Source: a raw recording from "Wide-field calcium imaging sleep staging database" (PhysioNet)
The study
A collection of widefield GCaMP recordings from 12 mice at 16.81 Hz, in 10 s epochs that the authors scored as wake, NREM sleep, REM sleep or artefact. The basis of the scoring and the mouse genotype are not stated here.

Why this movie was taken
It is one of many recordings made for sleep staging. This minute, from mouse Ms1, was picked to hold a change of state if there was one, not for what it shows, so it may be uneventful. Scored states: NREM from 0 to 30 s, REM from 30 to 60 s; no stimulus is mentioned. Single view of the whole dorsal cortex, front apparently up. GCaMP reports calcium; mid-grey is baseline, white +1.4%, black -1.4%, and outside the brain is black. One contrast is used throughout. 504 frames cover 60 s, each the mean of 2, enlarged 4-fold. Scale not recorded. Single cells are not resolved. The data are as processed by the authors; the whole-brain mean appears to have been removed, so shared slow waves are hidden and regions can look opposed. No areas are labelled.

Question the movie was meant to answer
Does the pattern of cortical calcium signal differ between the scored sleep states, and if so where and how?

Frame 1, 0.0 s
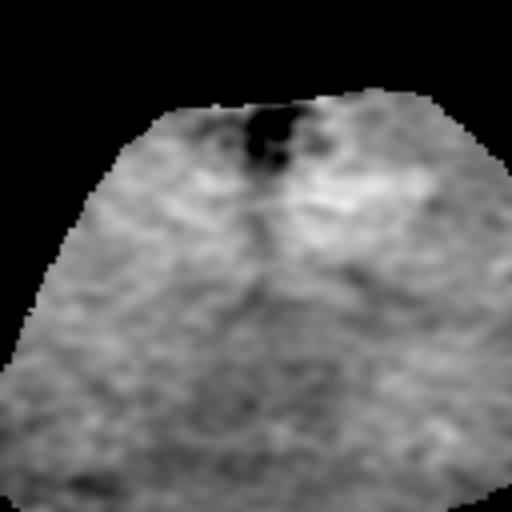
The dorsal cortex of both hemispheres is being filmed through GCaMP, so each patch reports summed calcium from many cells and their processes, probably mostly excitatory neurons, though the genotype is not given. Thalamocortical and long-range cortical connections, including callosal ones, normally make groups of areas rise and fall together. In NREM sleep, from other work, low cholinergic and noradrenergic tone lets cortical neurons alternate between firing and silence, producing slow waves that spread across cortex. In REM, cholinergic drive returns while noradrenergic cells fall quiet, and activity becomes more regionally distinct. The recording asks whether such a change in pattern appears at the scored switch at 30 s.

The animal is scored NREM now. Frontal cortex beside the midline, probably secondary and primary motor areas, carries calcium above the brain-wide average on both sides, more strongly on the right, while posterior medial cortex, probably retrosplenial, sits slightly below it. This could be one moment of a frontal slow wave, but a single frame cannot show spread, and with the mean removed the posterior dip need not mean silenced neurons. The very low patch at the front midline probably reflects blood in large veins or sinuses rather than neuronal calcium.

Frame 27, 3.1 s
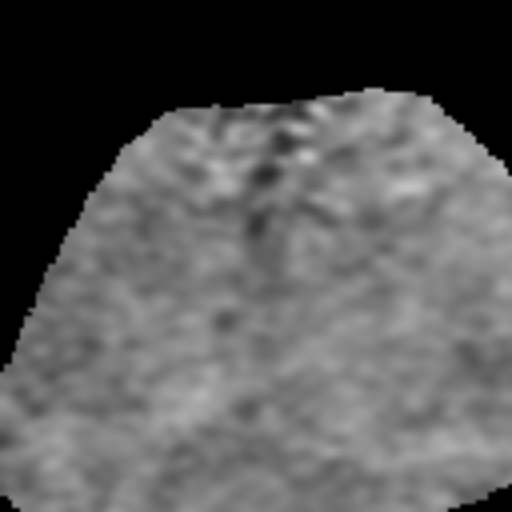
Frontal cortex stays above the brain-wide average for about 2.5 s, but its stronger side changes, so the two hemispheres are not locked in amplitude. The right frontal areas lead until about 1.1 s; then left frontal cortex, probably motor, becomes strongest at 1.6-2.0 s, with a weaker rise reaching back into probable somatosensory cortex. Posterior lateral cortex sits low on both sides then. By 2.6 s the left frontal calcium has dropped and middle and posterior medial areas are slightly raised; at 3.1 s most cortex is near the average.

This order fits frontal slow waves of NREM, perhaps successive local ones, with one passing backward, but half-second steps cannot prove travel. Near-uniform calcium now may mean regional differences have faded, or that areas share a level hidden by mean removal.

The front midline low nearly vanishes and returns within seconds, so vessel pulsation, movement or noise may contribute alongside the blood proposed earlier.

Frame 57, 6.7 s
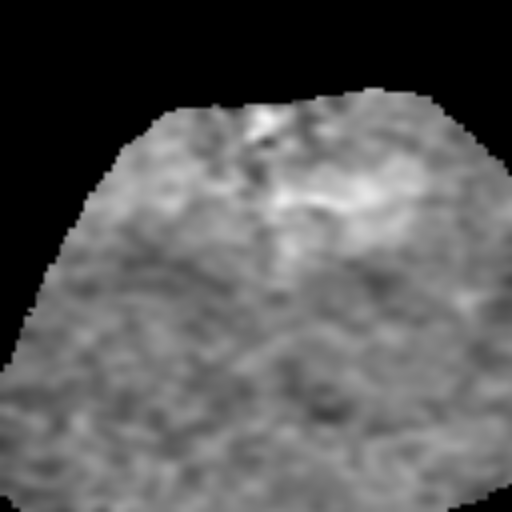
Cortex tips abruptly from near-uniform calcium into a posterior-high, frontal-low pattern and then swings back, as expected if frontal neurons fall quiet and later fire together in an NREM slow wave. Between 3.1 and 3.4 s calcium in middle and posterior cortex, probably somatosensory, parietal and visual, jumps by about 0.3% on both sides, strongest in left posterior cortex. The left rise fades by about 4 s while right middle cortex stays raised to 5 s. Frontal calcium keeps falling until both sides are lowest at 4.9 s. On the left the low then sits farther back, in probable somatosensory cortex, deepest at 5.4-6.1 s while frontal cortex recovers, which suggests a silent phase passing backward in roughly half a second; the right shows no equally clear sequence. By 6.7 s frontal calcium is high again, strongest on the right.

So fast a posterior jump fits synchronous firing, but the sagittal midline and a right-hand branch darken with it, so blood or slight movement may add to it. With the mean removed, the frontal lows could partly reflect the activity elsewhere.

The front midline turns high by 4.9-6.1 s, so its low is not fixed; changing blood volume or movement probably contributes.

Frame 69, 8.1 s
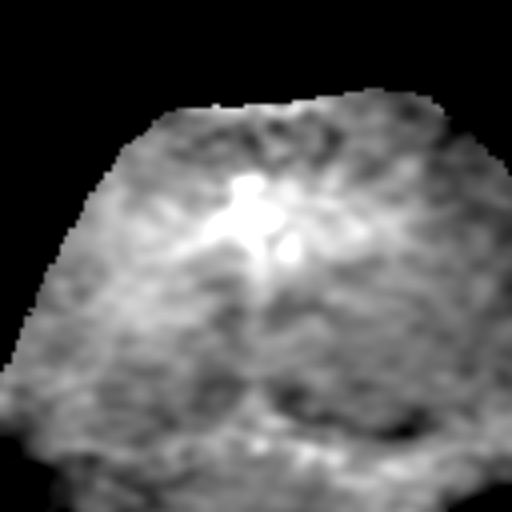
Right frontal cortex, probably motor, stays above the brain-wide average and strengthens until about 7.6 s. Left frontal cortex then rises, followed at 7.9 s by a band reaching back into left probable somatosensory cortex. This could be another slow wave recruiting the left hemisphere late, with callosal input perhaps contributing, while the right side shows no matching backward extension.

By 8.1 s something different dominates, probably movement or a sudden change in venous blood. Within about a quarter second the frontal midline passes the top of the scale in a branched shape, with a stem running back along the probable sagittal sinus and a fork near its posterior end. Such vessel-like geometry argues against purely neuronal calcium. Paired low and high bands along the posterior border, growing from 7.6 s, and strong lows at the brain edges favour movement, so part of the left rise may be contaminated. A twitch or brief arousal within scored NREM is possible, but nothing here confirms either.

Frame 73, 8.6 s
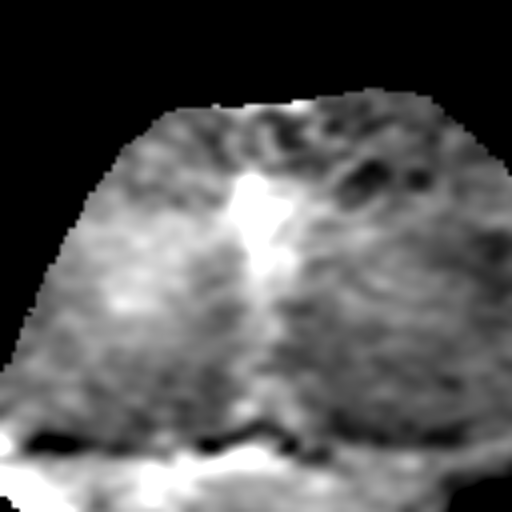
The brain is probably still shifting slightly under the window, or blood volume in its large veins is changing, while a separate calcium rise settles in left cortex. The posterior lows soften at 8.2 s, then from 8.3 to 8.6 s a sharp low-high pair forms along most of the posterior border. The left rear corner flips from very low to very high. Such sign changes at an edge fit displacement better than neuronal firing. The midline high persists, and its stem now reaches the fork, probably where the sagittal sinus meets the transverse sinuses.

Left probable somatosensory cortex strengthens in one place through 8.6 s while the high beside the frontal midline shrinks back. This smooth patch lies away from the edges, so it is more plausibly neuronal, perhaps the late part of a slow wave that began frontally. Its right counterpart stays near average and right frontal cortex falls, so the asymmetry persists, though movement could still exaggerate it.

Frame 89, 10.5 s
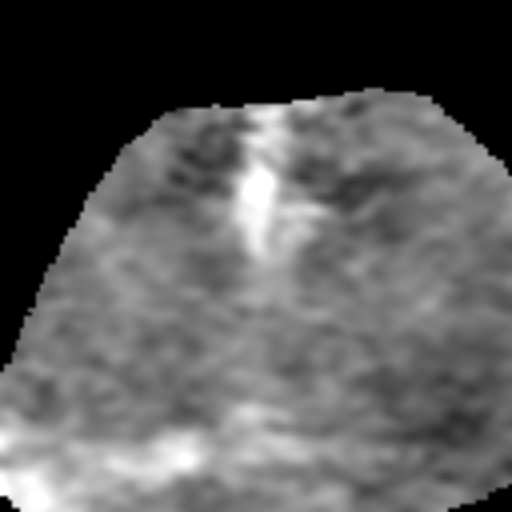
The raised calcium in left cortex peaks again and then dies away over about a second and a half, probably as neurons recruited by the local slow wave stop firing and GCaMP unbinds calcium. Left probable motor cortex is strongest at 8.9 s, when right frontal cortex is also briefly raised; it falls to less than half by 9.4 s and is near the brain-wide average by 9.9 s. Left probable somatosensory cortex fades later, reaching average by about 10.4 s. Matching right cortex shows only a weak rise around 9.6-10.1 s, perhaps late callosal or thalamic recruitment.

The paired bands at the posterior border nearly vanish at 8.9 s, return by 9.0 s and fade after 9.9 s, so the brain is probably shifting back and forth before settling; breathing or a twitch could do this. The left rise survives at 8.9 s without them, which strengthens its neuronal reading. A compact right frontal low does vanish with them, so the fall I reported there may be partly displacement.

The midline high outlasts both, narrowing as its posterior stem fades, which fits slowly changing blood in the sagittal sinus better than movement alone.

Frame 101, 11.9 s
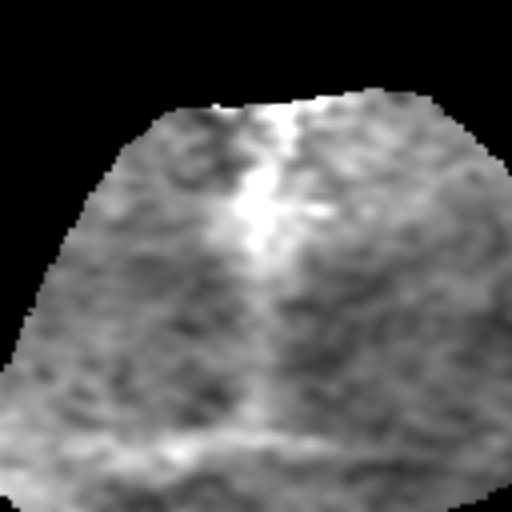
Blood in the dural sinuses and their tributaries is probably still changing in volume or oxygenation, and the signal now outlines this drainage system more completely. The frontal midline high widens by 11.0 s and keeps a thin right-hand branch, probably a draining vein. Its stem regains continuity with the posterior fork at 11.0-11.5 s, so the fading I reported was only brief. The fixed, branching shape, building over about a second without paired bands of opposite sign, favours blood over movement. It may be a delayed vascular response to the disturbance near 8 s, though the direction of blood change cannot be read here.

Right frontal cortex, probably motor, climbs from below the brain-wide average at 10.5 s to above it at 11.7-11.9 s, perhaps another local NREM slow wave. The left shows no matching rise; a patch beside its midline stays low. Middle cortex drops on both sides, lower on the right by 11.9 s; mean removal may contribute, so this need not be neuronal silence.

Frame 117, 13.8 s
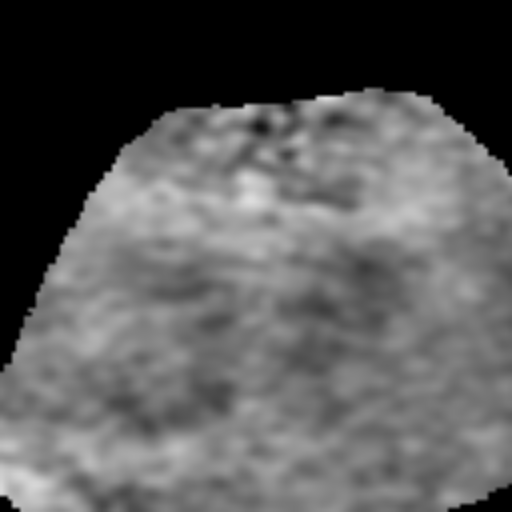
Left frontal cortex, probably motor, now joins the rise seen on the right, perhaps as a late-recruited part of the same NREM slow wave or as a separate local one. Its calcium spreads out from beside the midline at 12.3 s, reaches the lateral edge as a smooth band by 12.5-12.9 s, then weakens. The right, already on a plateau, fades as the left peaks, and by 13.8 s both frontal sides sit modestly above the brain-wide average. The missing left match I noted at 11.9 s was therefore a delay of up to a second. Blood signal may inflate the part nearest the midline.

The sinus signal meanwhile drains away from back to front. Its stem and posterior fork are already fading at 12.3 s and are almost gone by about 13 s, a decline spread over more than a second, while the frontal core stays high to 13 s and loses only part of its signal by 13.8 s; the right branch's site is slightly low by then. This gradual loss within a fixed branching outline fits blood draining or changing oxygenation without needing movement.

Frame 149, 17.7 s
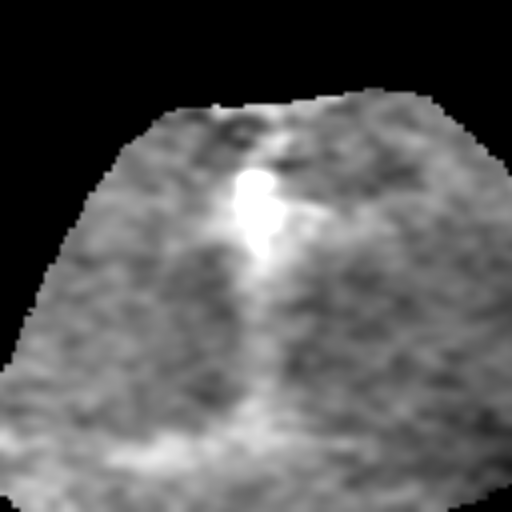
Local frontal activity fades and briefly returns, and within half a second blood in the dural sinuses probably changes again, about 9 s after the first episode. Right lateral frontal cortex, probably motor, forms a compact calcium high at 14.4 s, with a weaker left partner; it weakens by 15.1 s and is gone by 15.7 s, as a small, local NREM slow wave might. Most cortex then lies near the brain-wide average. At 16.3-16.7 s both middle cortices, probably somatosensory, drop together into compact lows as frontal calcium rises on both sides; the left low clears by 17.0 s. A short paired silent phase is plausible, though mean removal could deepen it.

From 16.8 to 17.0 s the frontal midline climbs past the top of the scale. The right branch and posterior fork are raised by 17.1 s while the stem between them is faint; by 17.7 s the stem joins them and the fork's left arm, probably along the transverse sinus, is high. The sharp paired bands at the posterior border do not return, so a large movement is not needed for this signal.

Slow vasomotion could repeat at this interval, but two episodes do not show a rhythm. Medial frontal neurons may add to the diffuse halo.

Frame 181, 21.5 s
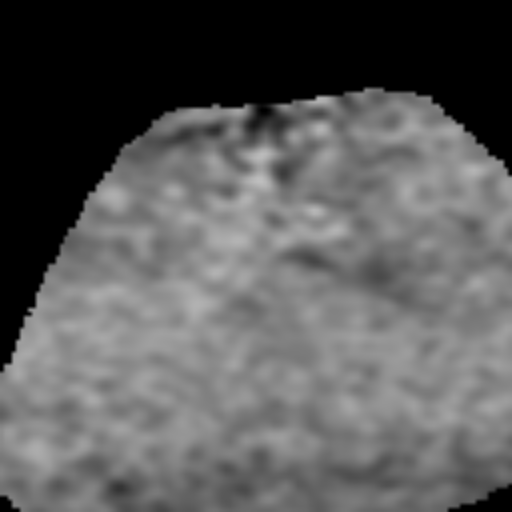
Frontal cortex, probably motor, produces a broad calcium rise while the sinus signal is at its height, probably another NREM slow wave that engages both hemispheres but the right more. It emerges by 18.4-18.7 s as a band reaching laterally on both sides. At 19.2-20.3 s lateral frontal calcium on the right is about twice that on the left, and by 20.2 s it is concentrated in patches flanking the midline. Blood in the right branch may inflate the medial part of the right patch.

Cortex just behind, probably somatosensory, is lowest at 18.7-20.2 s. Left posterior lateral cortex is raised by 20.2-20.9 s as the frontal signal falls, perhaps through later recruitment, but the intervening low argues against a simple backward sweep, and mean removal may exaggerate the opposition.

The stem and fork fade from about 19.3 s, and the sinus core breaks up and largely fades by 20.9 s. The front midline edge flips from high to low, so blood change and slight movement probably both contribute. By 21.5 s most cortex is near the brain-wide average, apart from a small right-sided low.

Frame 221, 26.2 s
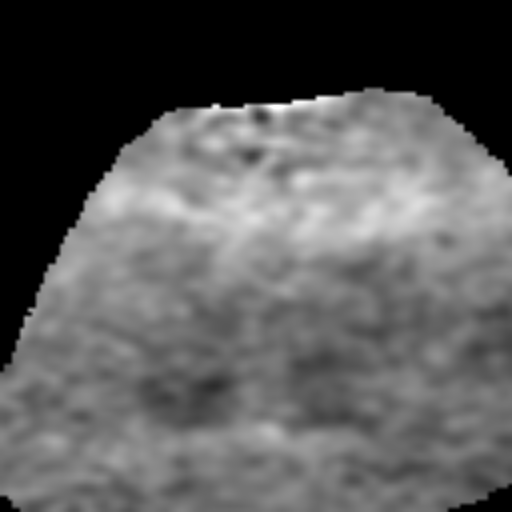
Frontal cortex, probably motor, rests for under 2 s and then becomes active on both sides in two separate rises, probably NREM slow waves. The first is brief, at about 23.0-23.8 s, stronger in right lateral frontal cortex, while left middle and posterior lateral cortex dips. Most areas lie near the brain-wide average before it and again by 23.9 s. Calcium is raised in both frontal areas by 24.7 s and is strongest in right lateral frontal cortex at 25.0-25.4 s. By 26.2 s a nearly symmetric band crosses both hemispheres farther back, while the front and the right lateral focus have dimmed. This could be backward spread or a further wave.

Posterior medial cortex, probably retrosplenial and neighbouring areas, now shows paired lows either side of the midline. They are deeper than their surroundings, so mean removal alone is unlikely to explain them; local quieting is plausible, and in other mice retrosplenial cortex was the least active dorsal area in NREM (PMC9653484).

The branched sinus high has not returned 9 s after its second onset, which weakens the suggested vasomotion rhythm.

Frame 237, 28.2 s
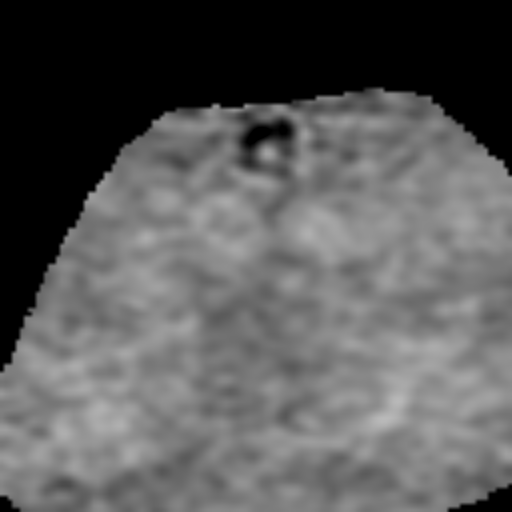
Both frontal cortices, probably motor areas, stay active together for about 1.5 s and then let go quickly, as expected if one or more NREM slow waves engage both hemispheres. Calcium fills in ahead of the band at 26.6-27.2 s, while the band's rear border stays nearly fixed until 27.6 s. The elevation dims at 27.8 s and is almost gone by 28.2 s. This stationary border weakens the backward spread I suggested at 26.2 s.

Middle and posterior medial cortex, probably somatosensory and retrosplenial, stays low through 27.6 s, with the low reaching left lateral cortex at 26.8-27.2 s. It recovers as frontal calcium falls, so mean removal may explain more of the opposition than I allowed. Posterior lateral areas end slightly raised on both sides.

The front midline deepens from 27.6 s into a low ring around a higher centre. It is opposite in sign to the earlier sinus highs, so blood change is likely, though the mixed pattern also fits slight movement.

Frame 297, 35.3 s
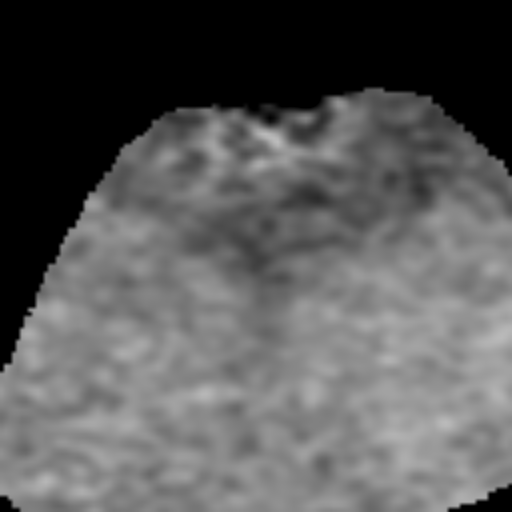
Frontal cortex, probably motor areas, ends this interval well below the brain-wide average on both sides, the reverse of the shared rises seen earlier. The animal is scored REM from 30 s, yet no abrupt change in pattern marks that time. Right frontal calcium is still raised in a compact patch at 31.7 s, then falls by 34.1 s; the low deepens and includes left frontal cortex at 35.3 s. These neurons may be quieter as REM begins, but an NREM-like silent phase remains possible, and mean removal could make activity elsewhere look like a frontal fall. A narrow low along the midline suggests that blood in the sinus or its tributaries also contributes.

Before this, left probable somatosensory cortex is low at 29.3-30.5 s, and the low then appears farther back and, by 32.9 s, more medially. Steps of 1.2 s cannot distinguish travel from separate local lulls. The front midline keeps changing sign, favouring movement or blood there.

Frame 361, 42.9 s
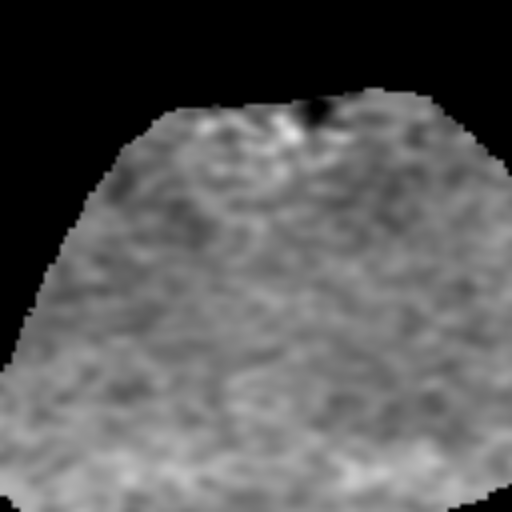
Frontal cortex, probably motor, stays unsettled and slightly low, while the rest of cortex shows only short, shifting rises, so no stable REM pattern has formed yet. As the frontal low eases, right middle cortex, probably somatosensory, is broadly raised at 36.6-37.8 s while left posterior lateral cortex is low. By 39.1 s both sides carry a patch just behind the frontal low, stronger on the left; these fade as left medial frontal cortex rises briefly at 40.4 s. Frontal cortex drops again at 41.6 s, deepest on the right, and partly recovers by 42.9 s. Repeated frontal lows mean the one at 35.3 s was not a single step into REM.

A raised strip along the posterior edge appears near 35.7 s, fades by 37 s and then builds slowly from about 38.5 to 42.9 s. It lies behind the place where the sagittal sinus forked earlier and crosses the midline without a gap, so it is probably blood in the transverse sinus or tissue behind cortex, and it should not be read as visual cortex. In other mice REM engages retrosplenial and visual cortex (PMC9653484), but posterior cortex ahead of this strip stays near average here. The speckled front midline still changes sign, so movement or blood probably dominates there.

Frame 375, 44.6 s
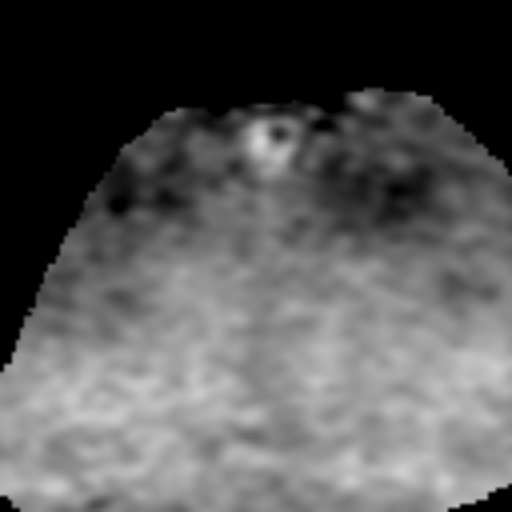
Posterior cortex on both sides, probably visual and retrosplenial areas, switches on quickly as frontal cortex, probably motor, falls well below the brain-wide average, the clearest front-to-back division so far. The right frontal low is visible by 43.2 s, the left is clear by 43.5-43.8 s, and both deepen through 44.6 s, with the right broader. Medial cortex between them stays near average, so paired lateral areas seem to quieten together, perhaps through shared thalamic or callosal input. The deepening takes over a second, rather long for a single NREM-like silent phase, though GCaMP's slow decay could stretch it. In other mice motor cortex is suppressed in REM while visual and retrosplenial cortex become more active (PMC9653484).

The posterior rise is a separate, faster event: calcium there climbs by about 0.3% between 44.3 and 44.6 s. Middle cortex and the strip behind the sinus fork hardly change in that step. Mean removal would shift all of them by similar amounts, so it cannot by itself make the posterior rise, although that rise may exaggerate the last part of the frontal fall. The front midline flickers between a spot and a ring, still favouring movement or blood there.

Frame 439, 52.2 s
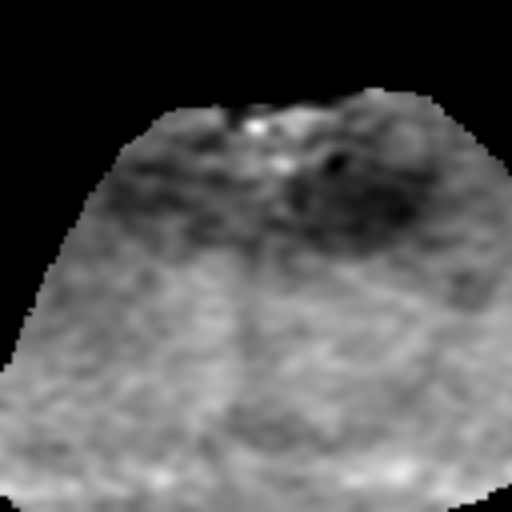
Posterior cortex, probably visual and retrosplenial areas, fires in repeated bilateral surges while frontal cortex, probably motor, settles into a lasting relative low. Calcium ahead of the sinus fork stays high until 45.5 s, drops at about 45.7-45.9 s, peaks at 46.2 s on both sides, and rises again at 47.1-47.5 s. From 48.3 to 49.3 s the rise narrows to paired patches flanking the midline. Surges of up to a second, spaced a second or two apart, resemble the occipital and retrosplenial activity, described as PGO wave-like, found in REM in other mice (PMC9653484), though no pontine or eye signal is available here. Frontal depth hardly changes at 46.2 s, so that surge is not simply its mirror image.

The frontal low persists for over 7 s without reaching the brain-wide average, far longer than one NREM silent phase. The right stays deeper, while the left eases most near 49.9 s. From 47.1 s the low bridges the midline, and its rear border barely moves, suggesting a regional change rather than a travelling wave.

The strip at the posterior edge dims near 47 s while the surges continue, so it behaves separately and probably reflects blood or tissue behind cortex. A small low at 52.2 s overlies the sinus fork and is probably blood too.

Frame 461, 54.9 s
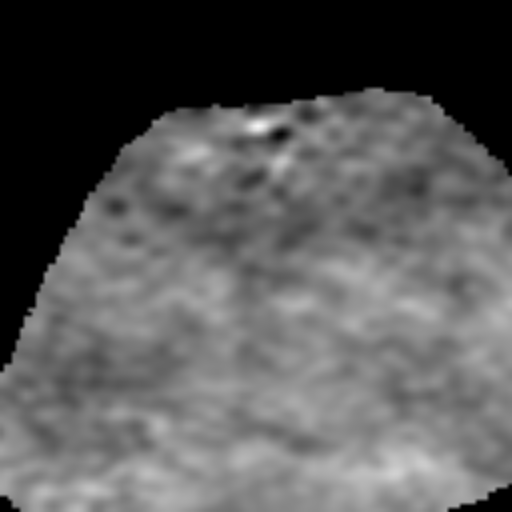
Frontal cortex, probably motor areas, comes back toward the brain-wide average in steps after nearly 12 s of mostly low calcium, so its relative quiet in REM is fluctuating rather than fixed. The right side is still the deeper at 52.7-53.1 s; at 53.6 s the left deepens too, making the low more symmetric. Both sides ease by 54.0 s, dip slightly again at 54.4 s and are only weakly low at 54.9 s. These shared half-second changes could reflect common thalamic or callosal drive on top of a slower state-related change. Such fast easing is hard to attribute to slow blood change alone, though mean removal may exaggerate it.

Posterior cortex, probably visual and retrosplenial, is quieter than during the earlier surges, and its remaining elevation fades as the frontal low eases. Left posterior lateral cortex dips at 53.1 s, recovers, and is low again by 54.9 s, probably a local lull. The strip behind the sinus fork stays raised throughout, sharpest at 53.1 s and then more diffuse, without following either region closely; slow blood change or tissue behind cortex remains its likelier source.

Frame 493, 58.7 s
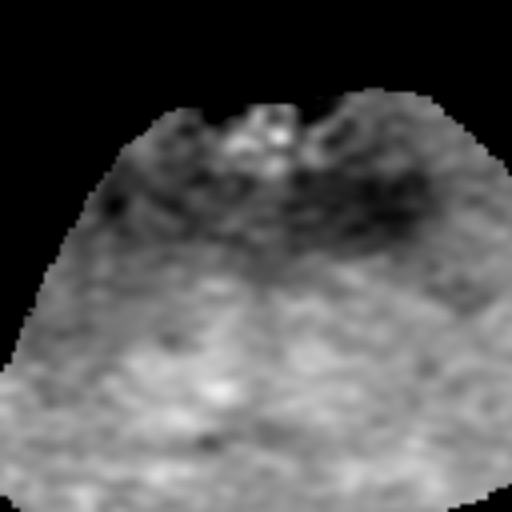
Frontal cortex, probably motor areas, returns to relative quiet, so the easing at 54.9 s was another brief recovery within a mostly low REM period. Both sides are low again by 55.5 s and ease at 56.2 s. The right then holds a compact low while the left recovers almost to average at 57.0 s, when posterior lateral cortex dips on both sides; the left rejoins by 57.4-58.1 s. Both deepen sharply by 58.7 s, the right most. The low's rear border hardly moves, which suggests repeated damping of the same areas, perhaps through weaker thalamic drive, rather than a travelling wave.

As the frontal low deepens, posterior medial cortex, probably retrosplenial and medial visual areas, switches on in paired patches from about 58.4 s, stronger on the left. Middle cortex and the strip behind the sinus fork do not rise with them, so mean removal is unlikely to create the patches, and local activation, like the earlier REM surges, is plausible.

In this minute, scored NREM shows brief frontal rises and REM develops recurring frontal lows with posterior surges, gradually rather than at 30 s. One transition cannot establish a state rule, and blood may contribute.

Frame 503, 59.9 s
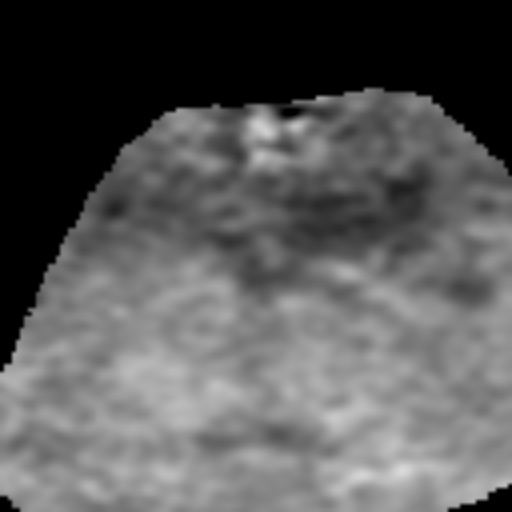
Paired posterior medial areas stay active together for about a second while frontal cortex, probably motor, remains relatively quiet, and then both sides of this contrast relax. The left patch strengthens at 58.9-59.0 s, and its weaker right partner is present throughout. Common thalamic or callosal drive could link the pair, as in the earlier paired surge at 48-49 s. A lower midline strip separates them, so they may include medial parietal or visual cortex as well as retrosplenial; blood in the sagittal sinus could also darken that strip.

The patches weaken by 59.3-59.5 s while the right frontal low is still deep, so mean removal alone does not explain them. Frontal cortex then eases from 59.6 s, more on the left, but stays low at 59.9 s, as in the earlier partial recoveries. The strip behind the sinus fork, clearest on the right, outlasts the patches, which again separates it from cortical activity. The scored REM period therefore ends with its front-to-back contrast weakened but still present.

